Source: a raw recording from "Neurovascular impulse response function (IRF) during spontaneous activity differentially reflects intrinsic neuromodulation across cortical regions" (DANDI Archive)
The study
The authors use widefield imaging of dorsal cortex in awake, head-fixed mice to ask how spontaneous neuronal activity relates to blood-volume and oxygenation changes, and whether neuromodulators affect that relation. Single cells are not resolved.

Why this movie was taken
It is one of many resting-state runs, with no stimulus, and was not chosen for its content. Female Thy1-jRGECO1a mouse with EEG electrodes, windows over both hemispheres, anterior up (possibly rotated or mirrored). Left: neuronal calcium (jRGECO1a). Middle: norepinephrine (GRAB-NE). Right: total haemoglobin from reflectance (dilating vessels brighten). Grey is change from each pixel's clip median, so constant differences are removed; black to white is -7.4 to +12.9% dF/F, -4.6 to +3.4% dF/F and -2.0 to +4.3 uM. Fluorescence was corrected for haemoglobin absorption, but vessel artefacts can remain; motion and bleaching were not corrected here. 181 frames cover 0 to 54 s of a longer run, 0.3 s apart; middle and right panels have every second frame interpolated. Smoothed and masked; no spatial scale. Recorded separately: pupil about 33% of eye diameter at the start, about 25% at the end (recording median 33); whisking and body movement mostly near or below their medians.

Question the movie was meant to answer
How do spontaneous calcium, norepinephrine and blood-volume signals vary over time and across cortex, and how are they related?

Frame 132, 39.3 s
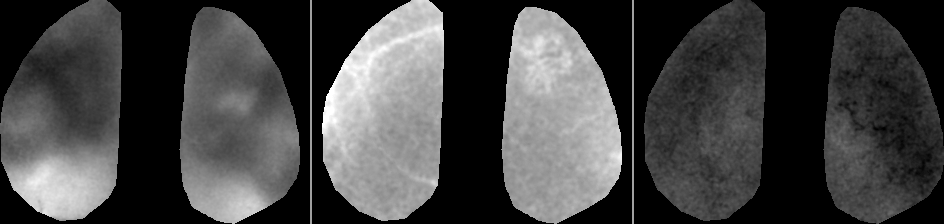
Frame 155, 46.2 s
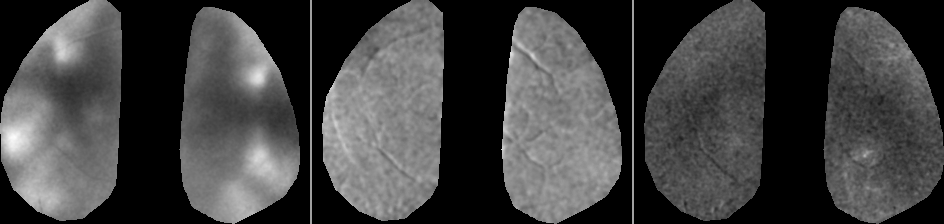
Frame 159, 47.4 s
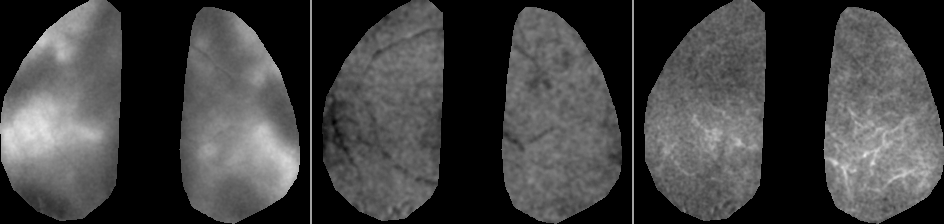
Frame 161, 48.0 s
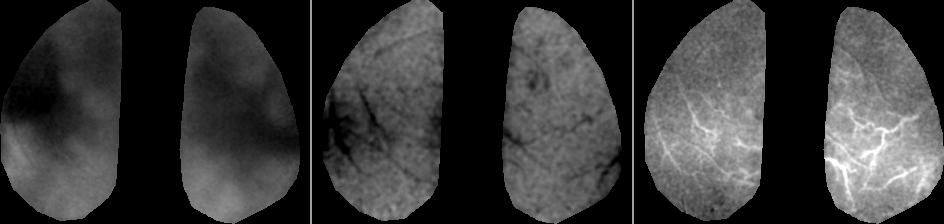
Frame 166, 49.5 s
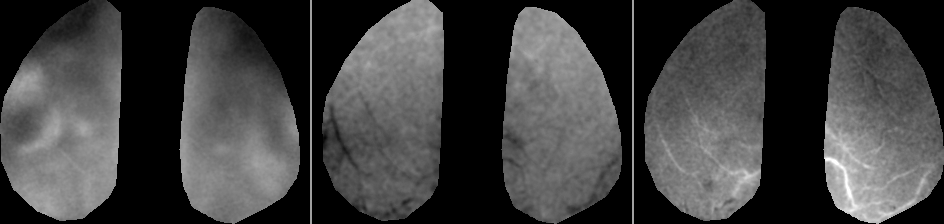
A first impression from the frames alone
Posterior firing leaves blood volume low at 39.3 s but precedes the largest dilation of the clip after 49.8 s. Seen: mirrored posterior calcium is bright at 39.3 s, yet at 39.9 s posterior cortex stays at or below median in total haemoglobin, and a posterior vessel in one hemisphere is dark. The volleys at 49.8, 50.4 and 51.3 s, in overlapping territory, precede saturating blood volume at 51.9-52.2 s. The norepinephrine signal is high in the first case and low in the second. Inference: vascular gain may depend on state, with high noradrenergic tone or a preceding dilation and undershoot blocking the first response, and drowsiness or lower tone permitting the second. Simpler explanations remain: one volley against three, a slightly raised movement score at 50-52 s, and weaker medial recruitment at 39.3 s.

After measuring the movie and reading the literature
Same-area bursts, different blood response, cause unresolved
In one mouse, a single burst of activity at the back of the cortex came while blood volume was already falling everywhere, whereas a later series of bursts came with a blood-volume rise two to three times larger than a simple rule predicts; this one recording cannot say why.

What could not be tested comes first: without EEG state, adrenergic blockade, blood pressure or a second matched pair, no cause is tested here. This is one mouse, one 54 s clip, one early volley and one late episode.

The pixels bear out the contrast. At 39.3 s both posterior cortices fire (calcium +8.6% left, +5.0% right), and posterior blood volume is about 0.5 uM below its clip median 0.3-0.9 s later. After stronger volleys at 49.8, 50.4 and 51.3 s it reaches +3.5 to +3.9 uM.

The first case changes meaning when the rest of the cortex is examined. Blood volume outside posterior cortex had already gone from +0.23 to -0.56 uM before the volley, reaching -0.93 uM at 39.6 s. A calcium-only model over-predicts; adding other-cortex blood volume fits 4 of 4 samples. Thus the fall is cortex-wide. Whether the volley had its own hidden effect is undecided: its fitted gain is 0.66-0.87 of expected with that term and 0.01 without, with a placebo spread of 0.59, and no volley-shaped blood-volume change follows. The 'high norepinephrine' label also needs correction: the signal was low before the volley and peaked after it, with the blood-volume trough.

The second case begins at 47.4 s, with earlier volleys. The calcium integral is about four times that of the first case. The early-trained model gives the timing, but the observed change is 2.2-2.8 times larger, about 1.8 times if clipped calcium is corrected by half. The shortfall precedes the slight movement at 50-52 s. All 7 of 7 volleys from 46.2 s on have gains above the 6 of 6 earlier ones, but they overlap and count as one episode.

Does norepinephrine set the gain? Over 13 volleys gain falls as prior norepinephrine rises (rho -0.73), but this rests on that one episode. Among 7 volleys before 47 s rho is -0.07, and among 10 in other movies +0.26. Two apparent counterexamples that I first counted against blocking turned out to be cortex-wide rises and are withdrawn. Starting blood volume correlates better with gain (0.88; 0.79 before 47 s), possibly through circularity. The norepinephrine and blood-volume traces mirror each other at zero lag (r -0.85), with visible vessel residue, although a mutant sensor in another mouse does not show this.

The nearest opened paper reports two- to five-fold larger blood-volume changes during sleep; the source abstract already says the calcium-only response depends on norepinephrine. What remains is one unexplained late excess, of low interest without state scoring and repeats.

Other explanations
1. High NE blocks the first response (about 12%). For: NE peaks with the HbT trough; over all 13 volleys gain falls with prior NE (rho -0.73). Against: 7 of those 13 belong to the one late episode; among the 7 volleys before 47 s (46.2 s included) rho is -0.07 (p 0.88), among 10 in other movies +0.26; NE before the 39.3 s volley was low; lagged NE of other cortex does not predict the missing response (z -4.0, -3.9). Limitation: NE and HbT traces are not independent.
2. Prior dilation and undershoot lowers the response (about 15%). For: gain rises with starting HbT (rho 0.88 of 13; 0.79, p 0.04, of 7 before 47 s). Caution: both come from the same HbT trace and its slow trend, so this can be circular.
3. One linear calcium response explains both (about 12%). For: a model whose training includes the late event reaches 2.7-3.0 uM there. Against: it over-predicts 39.6-40.2 s by about 1.2-1.5 uM; the early-trained model under-predicts late.
4. Late excess from low arousal, or from supralinear summation (about 60% for one or both). For: pupil 24-25%, lowest NE, excess from 48 s. Against: no sleep scoring; one episode.
5. Movement at 50-52 s (about 10% as main cause): barely raised, and the shortfall starts before (2.13 vs 0.68 uM at 48.6 s).
6. Residual haemoglobin in NE or calcium panels: NE-HbT r -0.85 at zero lag, slope -1.0 %/uM (r -0.64 before 47 s), and dark vessels in the NE panel. Mutant sensor, one other mouse: -0.04 %/uM, r -0.06, so not wholly artefact, but partly likely.

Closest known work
Nearest opened paper: PMC7758068, Turner 2020 (passages): in head-fixed mice that often fall asleep, HbT and arteriole changes in NREM and REM are 2-5 times larger than in the awake animal. Same: large blood-volume rise at low arousal. Differs: sleep scored, no NE or widefield calcium. What is left as new here: only one unscored episode with calcium and NE recorded together.
Source abstract (read): NE-dependent failure of the calcium-only response function; there at high arousal, here the largest failure is an under-prediction at lowest NE.
PMC4922613 (passages): local plus global haemodynamic components in visual cortex, global follows pupil. Matches the cortex-wide fall; differs in visual stimulation and no calcium.
PMC9941497 (passages): arterioles constrict at microarousals, oscillate in NREM; NE only suggested.
PMC10592480 (passages): resting widefield neural and HbT signals, consistent with linear convolution; no NE.
PMC11177117 (passages): similar two-fluorophore widefield method with GRAB-ACh.
PMC11209646, PMC8802326, PMC9235295: search openings only.

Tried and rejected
Withdrawn on checking: I had taken the 3.9 s volley and the 10.2 and 12.0 s volleys of rec_16137864 as responses at high NE. Other cortex rose equally (+0.70 uM; +1.03 uM; about 0 for 12.0 s), so they do not show a local response, with fitted gains 0.21, -0.70 and 2.53. The 24.3 s volley has gain -1.0 or -0.1 with the cortex-wide term and 1.26 without it, so single-volley gains depend strongly on the model.
Response functions learned from 3 other movies: in-movie r 0.33-0.52, inconsistent shapes, transfer r -0.39 to +0.44; the linear model is thus not portable between recordings. Leave-window-out correlation returned NaN (last sample unpredicted); only its residuals were used.
Processing: HbT and NE every second frame interpolated (effective 0.6 s), so a response shorter than about 1 s may be missed; white clipping lowers late calcium and late HbT; clip-median subtraction makes 'below median' depend on this 54 s excerpt; smoothing and masking cannot create the cortex-wide fall or the late rise. Unmodelled frames between calcium samples (0.3 s of 10 Hz data) may hide activity and alter the predicted size.

